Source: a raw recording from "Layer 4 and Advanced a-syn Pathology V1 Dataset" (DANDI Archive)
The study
Alpha-synuclein preformed fibrils, which seed Lewy-like aggregates, were injected into mouse primary visual cortex (V1), and neuronal calcium was imaged there in living mice months later. The collection follows layer 4 activity at 3-6 months and, in another mouse line, advanced pathology at 11-13 months.

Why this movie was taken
It is one of many recordings, a spontaneous-activity run (not labelled as visual stimulation) from Scnn1a-Cre:GCaMP8s mouse 1304, 6 months after injection. Whether this mouse got fibrils or was a control is not stated. Two-photon imaging shows GCaMP8s, targeted mainly to layer 4 excitatory neurons; it brightens when they fire and does not label aggregates. Left: fluorescence, fixed contrast. Right: same field, rise above each pixel's 30th percentile in this clip (dF/F), black 0% to white +51%; fine speckle is noise, embossed edges are tissue motion. The clip covers 59.6 s of a longer run (raw frames 1332-1931 of 3000, 10 Hz), with 4 raw frames averaged per frame (about 0.4 s), so faster events are blurred. Frames were rigidly aligned (largest shift 5 px) and smoothed; bleaching was not corrected. Spatial scale is not recorded; the view may be rotated or mirrored. The clip was not chosen for its content and may be uneventful.

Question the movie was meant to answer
What spontaneous calcium activity, if any, do the labelled V1 neurons show over this minute, where and when, and is it separable from noise and motion?

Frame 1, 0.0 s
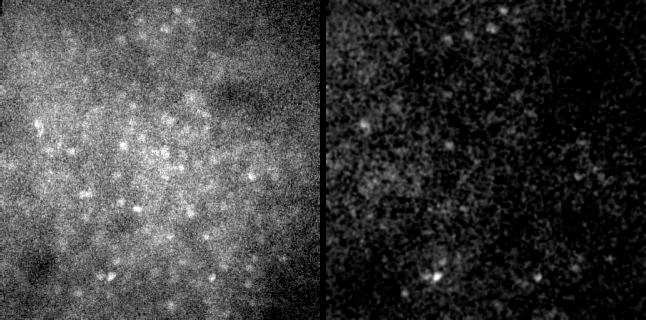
Excitatory neurons, mainly layer 4 cells of mouse V1, are being filmed through their own calcium. These cells normally receive visual input from the thalamus and also excite one another. When one fires, calcium enters through voltage-gated channels and GCaMP8s brightens quickly, then dims as calcium is pumped out and buffered. Activity without a labelled stimulus therefore reports ongoing thalamic and recurrent drive and the animal's behavioural state. Fibril-seeded alpha-synuclein pathology might alter that activity, but this mouse's treatment is unstated and aggregates are unlabelled, so no disease effect can be read here.

At the start, firing appears sparse. Dozens of compact, probably somatic spots sit in a haze of out-of-focus cells and neuropil, interrupted by dark patches that are probably blood vessel shadows. Only a few are above their own baseline: a closely spaced pair stands out most, with a faint halo that may be neuropil or scattered light, while a loose group far from it and several isolated cells are weakly raised. Some of the brightest cells show little rise, so their brightness probably reflects strong expression or steadily high calcium. The neuropil is also slightly raised on one flank. Because these signals may be decaying from earlier firing, one frame cannot give their onset.

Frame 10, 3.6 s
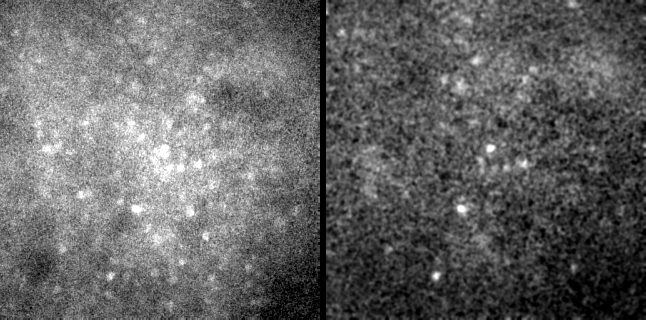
Firing passes from one small set of layer 4 neurons to another rather than recruiting the population together. A cell on one flank brightens by 0.8 s and fades over the next 2-3 s, and a cell on the opposite flank makes a weaker, shorter rise. Near the centre, another neuron starts rising around 2.4 s and is still strong now. The bright member of the early pair peaks near 0.8 s but stays raised, so it probably fired again or is clearing calcium slowly. One very bright neuron I had read as mainly strongly expressing climbs clearly by 3.2 s, so it is active too.

The background between cells falls to a low near 1.6 s, then rises broadly but unevenly by 3.6 s. That may be shared dendritic and axonal input, perhaps linked to arousal, but out-of-focus cells or a small focus shift could contribute. The compact, multi-frame rises are more convincing evidence of spiking.

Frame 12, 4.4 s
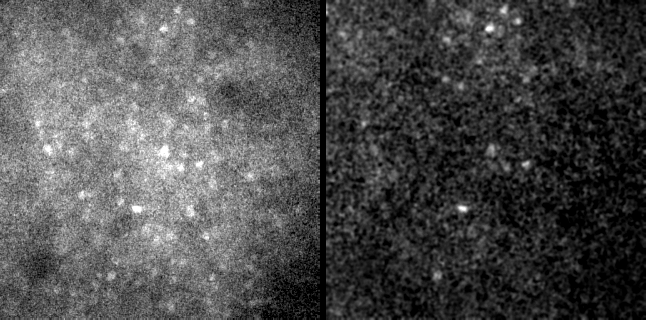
Activity shifts to a new local group of layer 4 neurons as the broad background rise ends. At 4.4 s several closely spaced cells brighten near one edge of the field, one of them strongly, from only a faint rise at 4.0 s. Neighbours rising together could share thalamic or recurrent input, but only one frame shows it clearly so far.

The three cells most raised at 3.6 s part ways. One drops sharply by 4.0 s, as expected once spiking stops and calcium is cleared. Another, near the centre, dims only in step with its surroundings and keeps its contrast against them, so its own calcium has not clearly fallen. The third stays strong, so it is probably still firing, because GCaMP8s usually decays within about a second of brief spiking.

The background is still raised at 4.0 s but falls across the field by 4.4 s. Shared neuropil input may be ending, but so abrupt a fall, as new cells appear and some outlines change, leaves a brief focus shift as an alternative. If the new group fades over several frames, firing becomes the better explanation.

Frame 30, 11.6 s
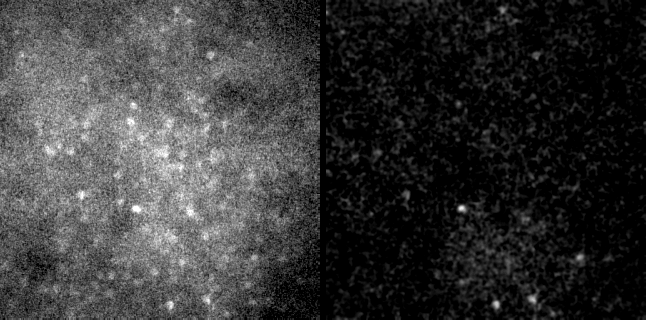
Firing keeps passing between small sets of neurons, often with staggered timing among neighbours. In the edge group, the strongest cell at 4.4 s has faded by 5.6 s, when its neighbour peaks; that neighbour weakens but stays raised to about 9.2 s, which favours spiking over the brief focus shift I suspected. A flank cell is bright at 5.6 s and nearly gone by 8.0 s. In the early pair, the brighter member fires again, peaking at 5.2 s, and its close neighbour follows at 6.8 s. Such staggering suggests loosely shared input rather than synchronous recruitment.

The persistently active neuron falls to near baseline by 9.2 s and is strong again at 11.6 s, so it probably fires in separate bouts.

At 10.4 s the background rises broadly with few distinct cells, then drops by 11.6 s; neuropil input and focus change remain possible. One diffuse patch outlasts that drop, near several newly bright cells, suggesting local neuropil or out-of-focus cell activity.

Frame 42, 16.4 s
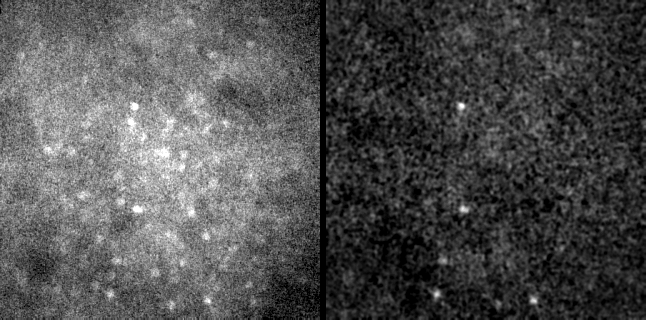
A few layer 4 neurons now sustain firing for seconds after a brief field-wide low. At 12.4 s the background drops everywhere and the diffuse patch disappears, perhaps because shared neuropil input lapses. The labelled cells remain recognisable, so a large focus shift is unlikely, but a small one could dim cells and background together.

A neuron near the centre begins rising at 13.2 s, peaks around 14.8 s and is still strong at 16.4 s. The persistently active cell weakens during the low, then recovers by 14.8 s, though some of that dip may be shared with the background. One edge neuron stays raised throughout, waxing and waning for about 5 s. These durations outlast the usual GCaMP8s decay after brief spiking, so repeated firing is likely. Another cell near that edge rises from faint at 15.6 s to clear at 16.4 s.

The background is broadly raised again by 16.4 s while the central neuron declines, so their activity is at least partly separable.

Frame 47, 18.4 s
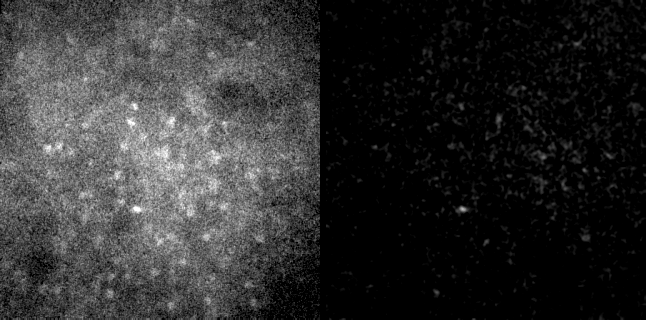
Firing in this set of layer 4 neurons winds down cell by cell, then the whole field sinks to a low. Of the two strongest cells near the centre, one fades from 16.8 s and is only weakly raised by 18.4 s, as expected when spiking slows and calcium is cleared. The other stays strong through 17.6 s and is still the clearest active cell now, so it probably kept firing longer. One of the two edge neurons drops out by about 17.2 s, while the other declines more slowly.

A small cell near the opposite edge is raised at 17.2 and 17.6 s, beside a diffuse patch that may be local neuropil; both are gone by 18.0 s.

The background falls unevenly from 17.2 s and drops steeply by 18.4 s. Waning shared input could explain this, but some cells look more distinct now without rising above baseline, which keeps a small focus shift plausible. The cells' staggered declines, begun before the steepest drop, still favour separate firing.

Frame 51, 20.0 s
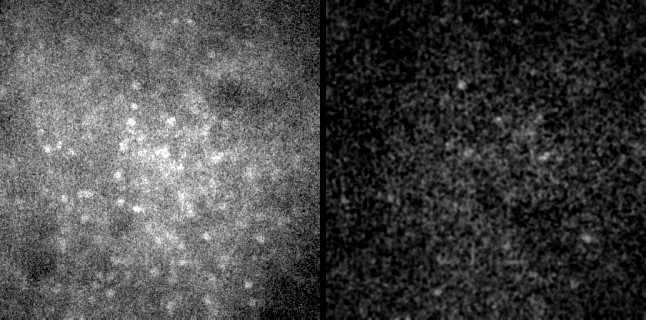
Layer 4 stays quiet for about a second, then shared activity seems to return abruptly while a few neurons rise above it. The field-wide low lasts through 19.2 s, and the persistently active neuron weakens to a small residual rise by 18.8 s, then is barely distinct from its surroundings by 20.0 s. It has probably slowed or stopped firing and is clearing its remaining calcium.

By 19.6 s the background rises broadly within one frame and stays raised. Thalamic or recurrent input reaching many dendrites and axons could do this, perhaps with a change in arousal, but brain movement remains possible because faint streaks appear at 20.0 s.

Some cells separate from that rise. One neuron toward an edge, only faintly raised before, brightens at 19.6 s and remains visible. Another, away from the centre, emerges weakly at 19.6 s and is clear at 20.0 s, while a third near the centre stays modestly raised in both. Spiking is likely, though two frames are thin evidence. Diffuse patches seen at 19.6 s mostly fade by 20.0 s.

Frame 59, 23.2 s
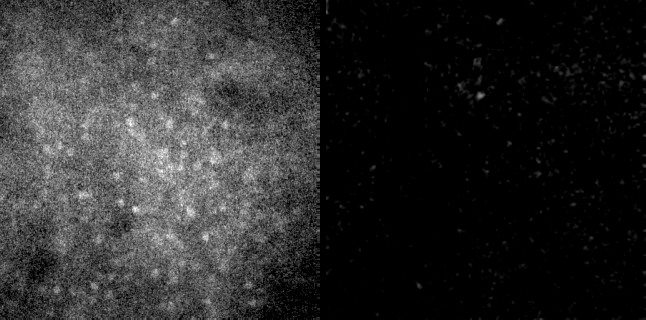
A local group of layer 4 neurons becomes active just as the broad background rise ends. The background eases at 20.4 s, builds to a field-wide high at 21.6 s and sinks in steps to a deep low by 23.2 s. One cell near an edge brightens at 21.6 s and peaks at 22.0 s, when a neighbour farther in joins it. By 22.8 s several cells form a loose string extending inward. Only the innermost remains clear at 23.2 s, while the edge cell has faded to a trace. Staggered thalamic or recurrent drive could explain this order, but it is too coarsely sampled to show activity passing from cell to cell.

Of the earlier cells, the one toward an edge dims, recovers at 21.2 s and then fades. Another near the bottom of the same field stays raised to 21.6 s. Both probably spiked repeatedly, whereas the cell clear at 20.0 s is almost gone within a frame, so its firing is less certain.

Waning neuropil input may underlie the final low, but many cells and the background dim together, so a small focus shift remains possible.

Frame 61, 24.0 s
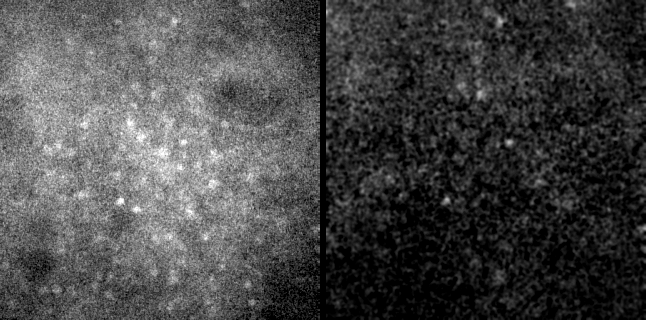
Shared drive seems to return to layer 4 within one 0.4 s step, and the recent local group outlasts the lull. The background lifts across the field at 23.6 s and stays raised at 24.0 s, more strongly on the side containing the string of cells. The string's innermost neuron is visible before, during and after this lift, so it is probably still firing. Its close neighbour is also raised, and the edge cell recovers from a trace, while a cell between them is clear at 23.6 s but nearly gone by 24.0 s.

Away from this group, one neuron emerges at 23.6 s and strengthens by 24.0 s, and another near the centre becomes distinct only at 24.0 s. New spiking is likely in the first and tentative in the second.

Renewed neuropil input could explain the broad lift. However, some cells sharpen as others blur and the large vessel shadow changes outline, strengthening the case for a small focus shift contributing here.

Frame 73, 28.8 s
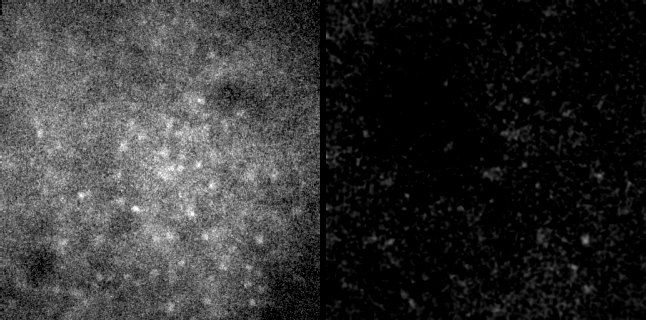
Layer 4 firing passes to new cells, before brain movement appears to interrupt the view. The background is raised across the field at 24.8 s, with a diffuse patch near the edge where the string of cells had been, probably local neuropil or out-of-focus cells. The string itself loses definition, while one neuron near the centre stays clear from 24.0 to 25.6 s and has faded by 26.4 s. Such persistence favours repeated spiking, then calcium clearance.

At 27.2 s two cells on one flank, neither strongly raised at 26.4 s, brighten and stand well above their surroundings. Spiking is likely, perhaps from shared drive. One weakens within a frame, while the other is still clearly raised at 28.0 s and fades by 28.8 s, but jagged frame edges and one smeared cell show movement at 28.0 s, so their decay cannot be timed closely.

The background sinks in steps from 27.6 s to a low at 28.8 s. Waning shared input would fit so gradual a fall, yet it follows the movement directly, so a changed imaging plane may contribute. One small cell is raised in every frame from 28.0 to 28.8 s. It is the neuron toward an edge that brightened near 19.6 s, so it has probably begun another bout.

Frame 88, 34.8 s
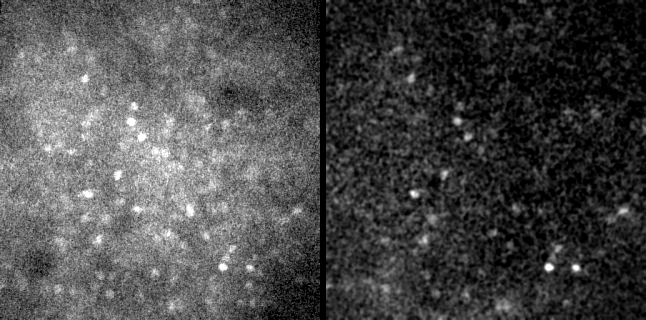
Two neighbouring layer 4 neurons probably enter a sustained bout of firing, and activity then spreads to scattered cells elsewhere. The pair, not evident at 28.8 s, stands out at 29.6 s and remains strongly raised through 34.8 s while the background rises and falls. Such persistence suggests repeated spiking, perhaps from shared input, but the plane was recovering from movement at their appearance, so a focus change may contribute to their rise and obscure its onset.

Several other cells join for a few seconds. One nearer the centre is clear from about 31.6 to 33.6 s, and the persistently active neuron climbs to a modest peak at 32.8 s; both are weaker by 34.8 s, as expected when spiking slows and calcium is cleared. Meanwhile a loose chain on the opposite side emerges faintly around 32.8 to 33.6 s and strengthens by 34.8 s, as the background lifts too. Recruitment by common thalamic or recurrent drive is plausible, but many of these cells also sharpen together, so slow refocusing could inflate it.

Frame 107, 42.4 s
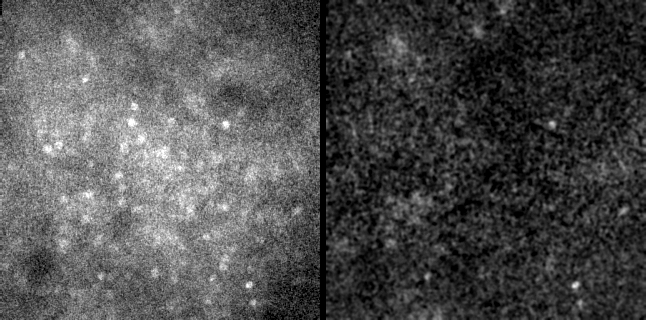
Layer 4 firing winds down cell by cell into a shallow field-wide dip, then resumes weakly in different neurons. The sustained pair declines from about 35.2 s, has lost roughly a third of its rise by 36.0 s and about half by 37.2 s, so its bout has probably ended and calcium is being cleared. The opposite chain does not fade as one: its central members dim by 36.0 s, while an outer cell holds a plateau until about 38-39 s and then declines partway by 40.0 s. Another outer cell peaks near 36.4 s and stays modestly raised. These separate time courses favour individual spiking over the slow refocusing I suspected, though focus could still have inflated their joint emergence.

The background eases by 38.4 s and is lowest at 40.0 s, only about 5% below its level at 36.0 s, before recovering by 41.2 s, perhaps as shared neuropil input slackens and returns. A diffuse patch beside the plateauing cell, probably local neuropil or out-of-focus cells, persists from about 35.6 s to the end of the interval. Two neurons emerge or strengthen from about 41.2 s and are clear at 42.4 s; spiking is likely, but a dark streak beside one warns of motion.

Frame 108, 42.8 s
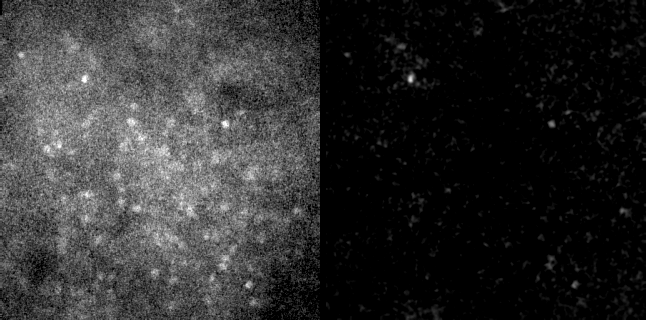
One layer 4 neuron holds its calcium while the rest of the field drops abruptly. This is the outer cell of the earlier chain, raised since about 34 s and weaker but still above its surroundings at 42.4 s. By 42.8 s it is the most raised cell in view, because nearly every other cell and the background dim by about 11% in one 0.4 s step, whereas its own brightness rises by about 4%. Renewed spiking could hold it up against the fall, but a strong new burst is not needed to explain so small a rise.

Of the two neurons that had been strengthening, one dims much less than the field, which supports real firing, while the one nearer the corner weakens. The diffuse patch shrinks to a remnant with the background, as expected if shared neuropil input lapses. Most cells keep their places and their contrast, so a large focus shift is unlikely. The cell that stands out looks slightly elongated, however, and a small movement may exaggerate its prominence.

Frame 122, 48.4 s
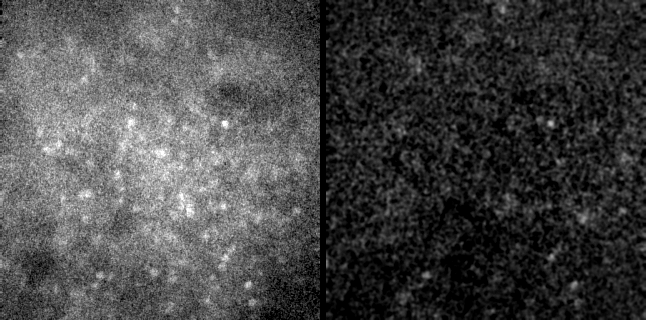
Layer 4 firing survives one of the deepest field-wide lows of the clip in a few cells, then returns as staggered activity. The background falls further to 43.6 s, recovers much of the loss by 44.0 s, and leaves the cells' pattern unchanged, so a large displacement is unlikely. The outer chain neuron is still the most raised at 43.6 s and fades to a trace by 44.8 s, as its long bout ends and calcium is cleared. Of the two recently strengthened neurons, the one nearer the corner has faded by 43.2 s. The other is nearly lost in the low at 43.6 s but stands out again at 44.0 s and remains raised to 48 s, so it probably keeps firing.

By 44.8 s one neuron on their flank is clearly raised; it stays so at 45.6 s and weakens by 46.4 s. A nearby cell is brightest at 46.4 s, and another at 47.6 s. Elsewhere, a pair close to one edge appears, but only one member persists. Such staggering favours separate spiking under loosely shared drive.

The background rises broadly by 46.4 s, perhaps as neuropil input returns. At 48.4 s most cells weaken against it, but smeared outlines suggest motion, so this may not mean reduced firing.

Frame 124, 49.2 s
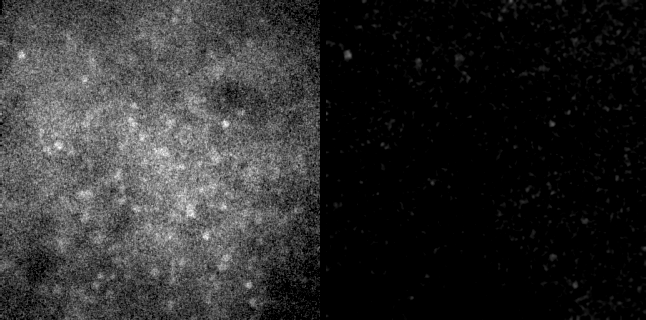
Layer 4 slips into another field-wide low, through which one neuron probably keeps firing. This cell, near a corner, is visible but not clearly raised at 48.4 s. It stands out by 48.8 s and is the most raised cell at 49.2 s, although its surroundings have dropped to or below baseline. Spiking is the likeliest reading, but its onset follows the smearing at 48.4 s, so refocusing may contribute.

Elsewhere, a neuron below the large vessel shadow dims by 48.8 s and is only a trace at 49.2 s, as expected if spiking stopped and calcium is being cleared. A bottom-edge cell stays weakly raised throughout.

The background falls unevenly at 48.8 s, then steeply everywhere by 49.2 s. Shared neuropil input may be lapsing, but one cell now shows a ring outline, probably GCaMP8s-filled cytoplasm around a dimmer nucleus, while other cells fade. That favours a focus change contributing, so the low cannot be read as silence alone.

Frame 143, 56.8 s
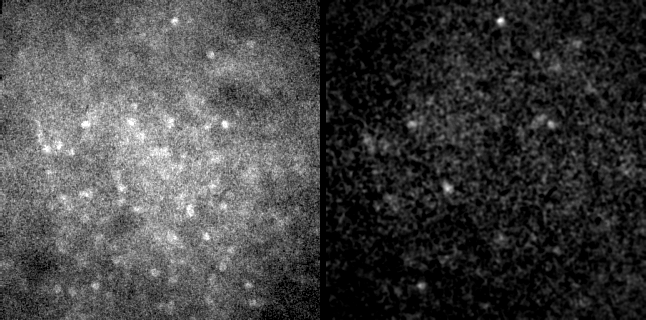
A few layer 4 neurons now sustain activity across another field-wide low. A cell near one edge, not raised at 49.2 s, is bright by 50.4 s. It is the edge neuron that joined the string of cells at 22 s. It dims around 54.4 s but is strong again at 55.6 and 56.8 s, so it probably fires repeatedly for over 6 s. A small cell near the opposite edge also stays modestly raised from 50.4 s onward.

The background lifts mainly on one flank by 51.6 s, then falls in steps to its deepest at 54.0 s. Two neurons rise against that fall. One beyond the large vessel shadow brightens sharply at 53.2 s and then decays. The flank neuron that was active near 45 s is raised again by 51.6 s and strongest at 54.4 s, while nearly everything else is near its minimum, and has weakened by 56.8 s. Such opposite courses separate their firing from the background, though a focus change could exaggerate the peaks.

The corner cell I thought was still firing has faded by 50.4 s, so a brief burst or refocusing fits better.

After 54.4 s the background returns most strongly on the other side. Regional neuropil input could do this, but so could slight tilting of the imaging plane. With that return, a neuron near the centre appears at 55.6 s and stays strong to 56.8 s, probably as it starts spiking.

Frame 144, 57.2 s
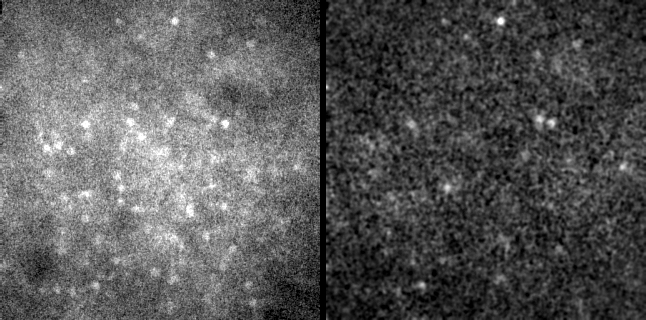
Shared activity probably now reaches the flank of layer 4 that lagged at 56.8 s, because the background there lifts within one 0.4 s step and the rise becomes nearly field-wide. Thalamic or recurrent input to many dendrites and axons could do this. However, smeared cells on that flank become separate spots and the vessel shadow changes outline, so recovery from brain movement probably contributes.

A few neurons still stand above this rise. The edge cell active since 50.4 s remains the strongest, and the small cell near the opposite edge stays modestly raised, both consistent with repeated spiking. The neuron near the centre looks weaker only because its surroundings brighten; its own signal holds, so it may still be firing.

Elsewhere, two close neighbours are now both clearly raised, where one was only a diffuse patch before, and another cell emerges near a side edge. New spiking is plausible, but sharpening after movement could exaggerate both changes.

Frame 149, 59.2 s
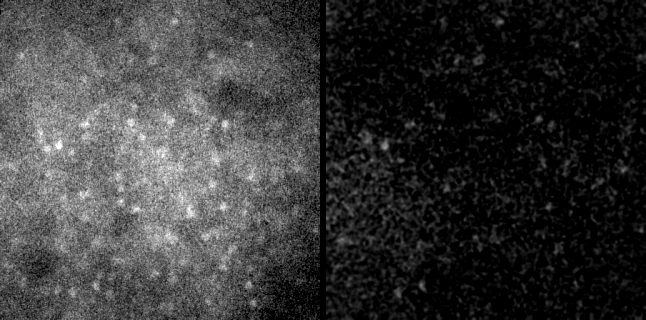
Layer 4 firing winds down cell by cell before another lull, much as it did near 18 s. The neuron near the centre declines from about 58.0 s and is weak by 58.8 s. The two close neighbours stay clearly raised through 58.0 s, supporting spiking over mere sharpening; one outlasts the other at 58.8 s, and both are faint by 59.2 s. The long-active edge cell and the small cell opposite decline gradually, as expected when spiking slows and calcium is cleared. The side-edge cell instead strengthens to about 58.0-58.4 s before dimming, so it probably spiked again on its own schedule.

The background holds until 58.4 s, then falls, steeply by 59.2 s, sparing one flank. There, a bright neuron becomes the clearest raised cell, but its rise is modest, so new firing within residual local neuropil activity is only possible. Lapsing shared input could explain the low, but a tilt or focus shift could too. The staggered declines that precede it are therefore better evidence of separate neuronal activity than the lull itself.

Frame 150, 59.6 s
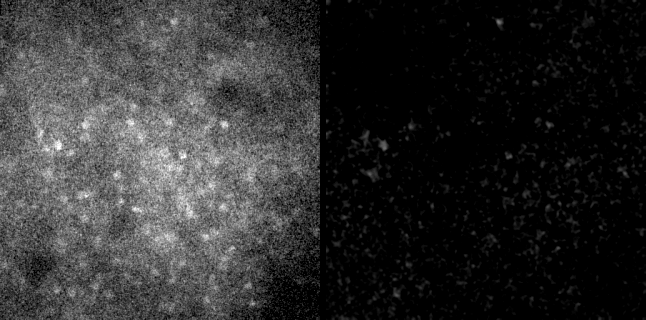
Layer 4 ends the minute in a deeper lull, with a few neurons still holding calcium above their own baseline. The bright cell on the spared flank stays raised as the background around it falls further, but it dims by nearly as much as most other cells, so continued firing there is only tentative. A diffuse neighbour persists, and a faint patch appears close to the pair, perhaps local neuropil or an out-of-focus cell. The long-active edge neuron remains weakly raised, while the small cell near the opposite edge drops toward baseline, so even these two long bouts end separately.

Lapsing shared input could explain the deepening low. However, one cell near the centre becomes a distinct spot with barely any rise while another nearby dims and blurs, so a small focus shift may contribute. Over the clip, sparse, staggered firing in individual neurons is the best-supported activity; the field-wide rises and lows have no settled cause, and neither says anything about fibril effects.

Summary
Layer 4 excitatory neurons of V1 combine thalamic input with excitation from one another. Spiking admits calcium, which GCaMP8s reports, and the signal decays as calcium is cleared. Over this minute, activity was sparse and passed between small sets of cells: on average about one in twenty of the resolvable cells stood above its own baseline at once, and never more than about one in nine. A close pair was raised at 0 s, an edge group from 4.4 s, and central neurons between about 13 and 18 s. A string of cells followed at 22-24 s and another pair at about 29.6-36 s. A chain emerged around 33-35 s, and one outer member stayed raised until about 44 s. An edge neuron that had joined the 22 s string was active again from 50.4 s almost to the end. Such long rises suggest repeated spiking.

The background also rose and fell, with lows near 1.6, 12.4, 18.4-19.2, 23.2, 28.8, 43.6, 49.6, 54.0 and 59.6 s. The deepest, at 43.6 and 54.0 s, were about 16% below the usual level. Shared input, perhaps tied to arousal, could drive this. Movement is visible at times, as at 28.0 s, but in most lows the cells keep their pattern.

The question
Partly answered. Spontaneous activity in individual neurons is well supported: compact rises last several frames, decay at different times and sometimes oppose the background. The best evidence is the edge group at 4.4-9.2 s, the central cells at 13.2-18.4 s, the staggered fading at 35-40 s, and the two cells that brightened at 53.2 and 54.4 s in the deepest lull. These stand apart from speckle and mostly from motion.

Field-wide changes have no settled cause. Most lows show no measurable change in which structures are in focus, so a large displacement is unlikely, but small axial shifts and instrument or blood-flow effects cannot be separated from shared neuropil activity. Two other recordings of the dataset also show field-wide swings. Spike counts and fast synchrony cannot be recovered at 0.4 s sampling, and no fibril effect can be inferred.

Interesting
First, the lows dim cells and neuropil together. A lapse of input to the whole network could do so, but so could any change in excitation or collection of light. The lows resemble one another only very slightly more than chance, giving weak support to a repeated shift in depth with posture or locomotion. In awake mouse V1, axial shifts of several microns do occur (PMC7318612). Low confidence; test with a calcium-independent second fluorophore, fast z-stacks and behavioural tracking.

Second, a few neurons hold activity for seconds and some fire again much later. One persistently active cell, raised in bouts up to about 35 s, stays near baseline from about 38 s. It may have left a prolonged high-firing state, or the plane may have drifted slowly. Moderate confidence in long bouts, low in that state change; test with the full recording, volumetric imaging and targeted electrical recording.

Third, neighbours often become active in the same few seconds but peak separately. Activity of nearby cells is weakly correlated, more than in time-shuffled traces, and the correlation fades with distance. That suggests loosely shared thalamic or recurrent drive, though residual neuropil or local motion could add to it. Low to moderate confidence; test with faster imaging, motion-independent labels and thalamic silencing.

